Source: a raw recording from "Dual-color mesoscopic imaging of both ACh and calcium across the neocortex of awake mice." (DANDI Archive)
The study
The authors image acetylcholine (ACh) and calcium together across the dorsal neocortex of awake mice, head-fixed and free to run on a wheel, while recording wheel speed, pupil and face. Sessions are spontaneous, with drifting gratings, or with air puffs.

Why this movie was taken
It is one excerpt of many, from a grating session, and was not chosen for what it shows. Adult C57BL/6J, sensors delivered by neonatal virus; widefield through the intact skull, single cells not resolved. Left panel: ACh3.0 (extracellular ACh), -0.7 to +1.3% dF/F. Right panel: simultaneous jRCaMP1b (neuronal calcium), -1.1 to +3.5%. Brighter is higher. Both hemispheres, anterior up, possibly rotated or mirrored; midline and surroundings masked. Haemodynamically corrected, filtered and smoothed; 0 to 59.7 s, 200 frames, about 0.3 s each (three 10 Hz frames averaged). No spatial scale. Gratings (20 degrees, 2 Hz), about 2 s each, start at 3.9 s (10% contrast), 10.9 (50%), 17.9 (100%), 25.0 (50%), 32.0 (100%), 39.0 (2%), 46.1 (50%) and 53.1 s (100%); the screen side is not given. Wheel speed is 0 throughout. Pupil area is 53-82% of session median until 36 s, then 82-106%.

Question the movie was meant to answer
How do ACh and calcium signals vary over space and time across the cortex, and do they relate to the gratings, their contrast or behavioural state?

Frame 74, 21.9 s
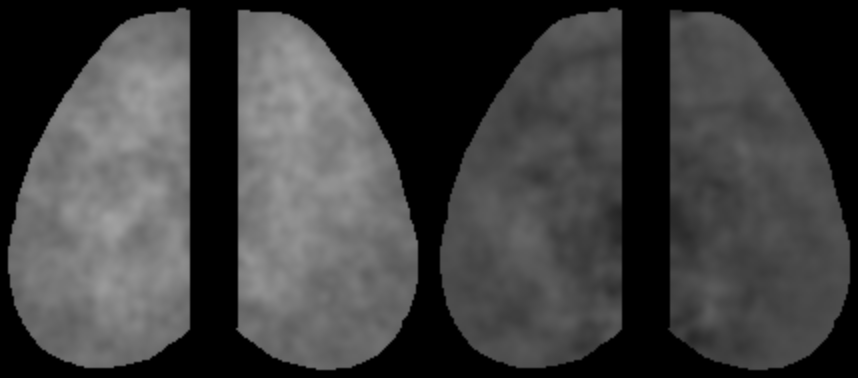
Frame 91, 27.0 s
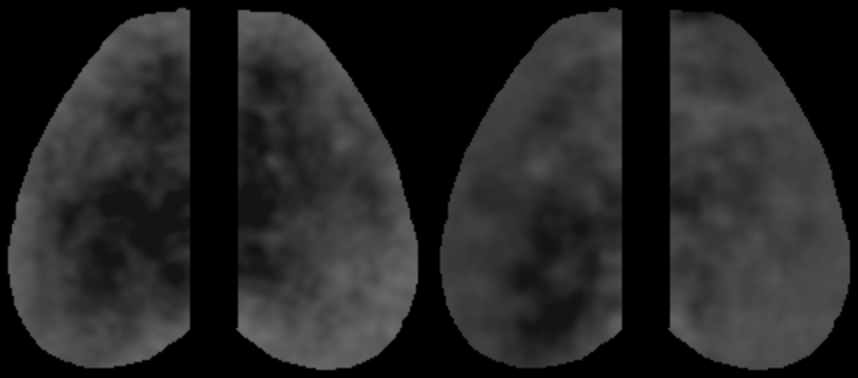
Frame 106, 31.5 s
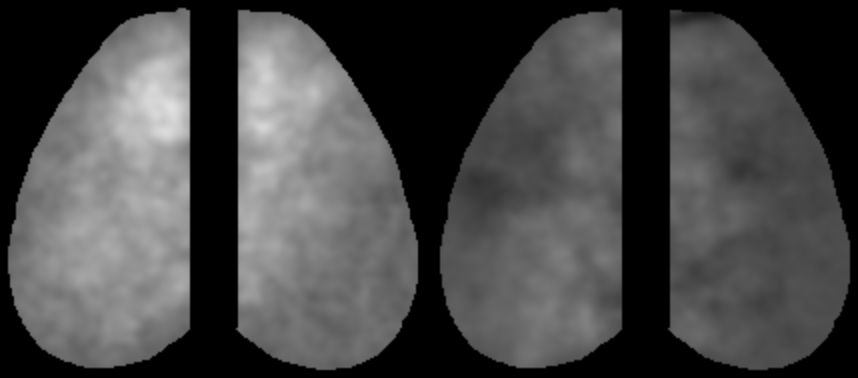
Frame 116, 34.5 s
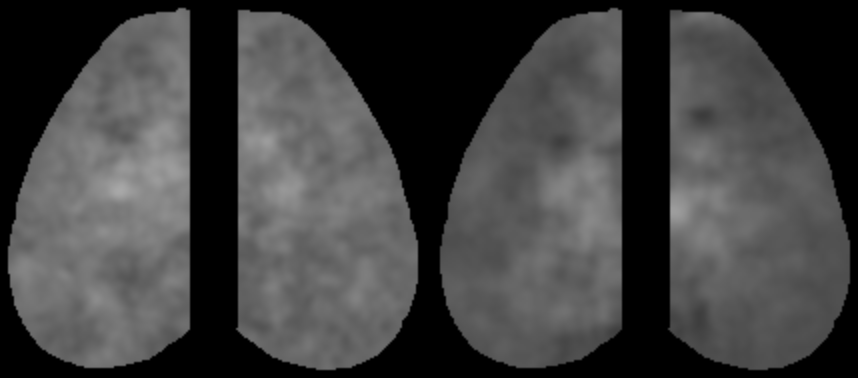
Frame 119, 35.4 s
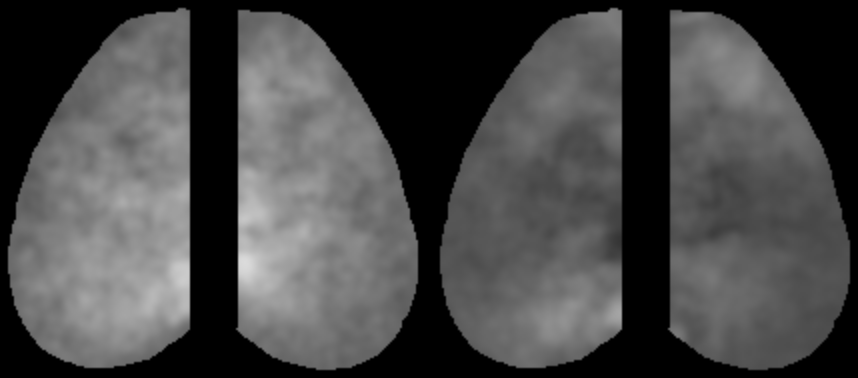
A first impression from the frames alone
Retrosplenial-like calcium bursts while ACh is at its lowest, possibly ripple-linked. Seen: ACh stays very low medially, touching the scale floor between 27.0 and 30.0 s, while calcium peaks beside the posterior midline at 27.9 s and, more sharply and on both sides, at 29.7 s. Some calcium remains there at 30.6 s (frame 103). Similar posterior medial calcium at 3.3 s (frame 12) and 16.2 s comes without a matching ACh burst, so this may be a separate event class from the joint surges. Known: low ACh favours hippocampal sharp-wave ripples, and retrosplenial cortex is activated around ripples in other work. Inference: these could be cortical signatures of offline hippocampal events in a low-arousal mouse (small pupil). The main alternative is that blood drawn in by active neurons darkens ACh3.0 and creates the apparent trough.

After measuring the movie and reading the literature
Two midline calcium bursts during low acetylcholine
In a resting mouse, two brief bursts of neuronal activity beside the rear midline of the cortex fell inside one four-second dip of the acetylcholine signal, whereas the other 20 large bursts in three recordings of this mouse did not fall at low acetylcholine; why is not known.

The decisive tests are missing: there is no 395 nm control trace, no sleep scoring and no hippocampal recording. One available test of the low-arousal idea largely failed.

What is seen is narrow. In this resting mouse, calcium bursts beside the posterior midline usually come with a cortical ACh surge: 13 of 17 peaks in the clip are at or above the 85th ACh percentile. Two are not. At 27.9 and 29.7 s calcium rises by about 1.5 and 2.2% while ACh sits at -0.5%, inside a 3.9 s trough longer than any in this mouse's other clips. They are 2 of 22 large bursts over three clips, and share one trough, so this is one episode. They cover less cortex than seven large coupled bursts. ACh shows a small blip at 29.7 s, about a quarter of the usual, so coupling there is weak rather than absent. Of the reader's supporting examples, 3.3 s has an ACh rise and 16.2 s is weak.

Why it happens is untested. I favour, at 40%, a spell of weakened coupling as arousal sinks: the pupil is at its clip minimum, and calcium-ACh correlation is lower at small pupil in three of three clips of this mouse. A second mouse with a very small pupil has 9 of 13 large bursts at low ACh, though these are broad. Against it, only 2 of 7 large small-pupil bursts in this mouse are decoupled, and in 16120106, with a still smaller pupil, bursts at 36.6 and 46.2 s carry strong ACh surges. Burst area does not follow ACh in the second mouse.

Blood remains possible. ACh is already low 0.9 s before the first burst, so these bursts did not start the trough. But a smaller burst and a grating came just before, the sensor is vulnerable (PMC12119086), and the correction could not be checked. Chance is open too: p is about 0.06 at the 5% cut, with no enrichment at 20%. Frame averaging would blur bursts, not invent opposite signs; the authors' regression might deepen a trough.

The ripple link is speculation here. The nearest paper opened, PMC7181800, already describes retrosplenial packets coupled to ripples in quiet waking; PMC9876570 reports retrosplenial voltage falling around awake ripples. Only the simultaneous ACh level would be new. The source paper could not be read. Next: all sessions at 10 Hz, bursts sorted by pupil, with the 395 nm trace alongside.

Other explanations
1. Blood-related darkening left after correction, about 25%. FOR: PMC12119086 finds GRAB signals heavily contaminated; negative correlation in rec_16120130 is what undercorrection would give; ACh dips again after 29.7 s. The trough starts about 1 s after a small coupled burst at 25.8 s and during the end of a grating, so an earlier activity-driven blood response is possible. AGAINST: ACh is -0.60/-0.52 at 27.0 s, 0.9 s before the first reported burst, so those bursts did not start it; fitted calcium effect at 0.9-1.8 s is only -0.02 to -0.04% per 1% calcium (mixed with real release); bursts of 2% or more have later minima of only -0.07 to -0.35, though a small one (8.7 s) is followed by -0.48. Decisive test (395 nm trace) not available.
2. Chance meeting of ordinary bursts and an unusually long trough, about 25%. FOR: shift p about 0.06, no enrichment at the 20% cut, one trough. AGAINST: residuals of -3.7 and -3.9 SD (these share the trough, so are not independent).
3. Ripple-linked retrosplenial activation, about 5-10%, untested. FOR: region and synchronised waking state fit PMC7181800. AGAINST: same-region bursts mostly come WITH ACh; awake aRSC voltage falls around ripples and its glutamate rise is among the lowest (PMC9876570).
4. Motion or optical transient beside the midline, under 5%: bursts last about one frame, but coupled bursts are as brief (17.7, 21.3, 50.1 s), and 27.9 s has opposite maps in the two channels (r -0.23). No motion trace to test.
5. Visual off-response, under 3%: 0.9 and 2.7 s after grating end, visual ROIs weaker.

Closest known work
NEAREST: PMC7181800 (opened): in awake immobile head-fixed mice, granular retrosplenial cortex shows population packets in synchronised epochs, coupled to ripples. Same: region, resting state, brief bursts. Differs: electrophysiology, packets of tens of ms, no ACh. Left as new: only the simultaneous cortical ACh level, on 2 events in this mouse.
PMC9876570 (opened): awake widefield voltage/glutamate around ripples; no ACh; retrosplenial voltage falls.
PMC7096182 (opened): strongest ripple-related modulation in retrosplenial cortex under urethane and head-restrained sleep; no ACh imaging.
PMC12303588 (opened): small movements suppress ripples; cites Zhang 2021 for ACh falling at ripples (not opened).
PMC5105162 (opened): pupil tracks cholinergic axon activity.
PMC12119086 (opened): blood contamination of GRAB sensors; ACh3.0 was tested with two-photon imaging, and its running response exceeded the vessel signal while its grating response resembled GFP.
PMC13251989 (opened): arousal and ACh in sensory and prefrontal cortex; no retrosplenial bursts in the passages read.

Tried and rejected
Low-arousal prediction within the mouse: 2 of 7 large small-pupil peaks decoupled, both in one trough. Enrichment at low ACh in the main clip: none at the 20% cut. Medial-minus-lateral focality index: no relation to ACh (rho -0.14). Area-ACh relation in other mice: absent (rho -0.29, n=24; 0.21, n=7; 0.21, n=7). Negative calcium-driven kernel: too small, but confounded. Shared one-frame artefact: not supported at 27.9 s, partial map similarity (r 0.45) at 29.7 s. Duplicate frames: none. PROCESSING: the clip averages three 10 Hz frames and is median-filtered and smoothed, which blurs and shrinks bursts and blocks timing under 0.3 s, but cannot create opposite-sign events in two channels; the authors' haemodynamic regression and filtering could create or deepen the trough and could not be checked; a 60 s excerpt leaves one trough per clip and makes percentiles clip-relative. Not possible: 395 nm, face, 10 Hz data, LFP, insensitive sensor. All ten searches used.

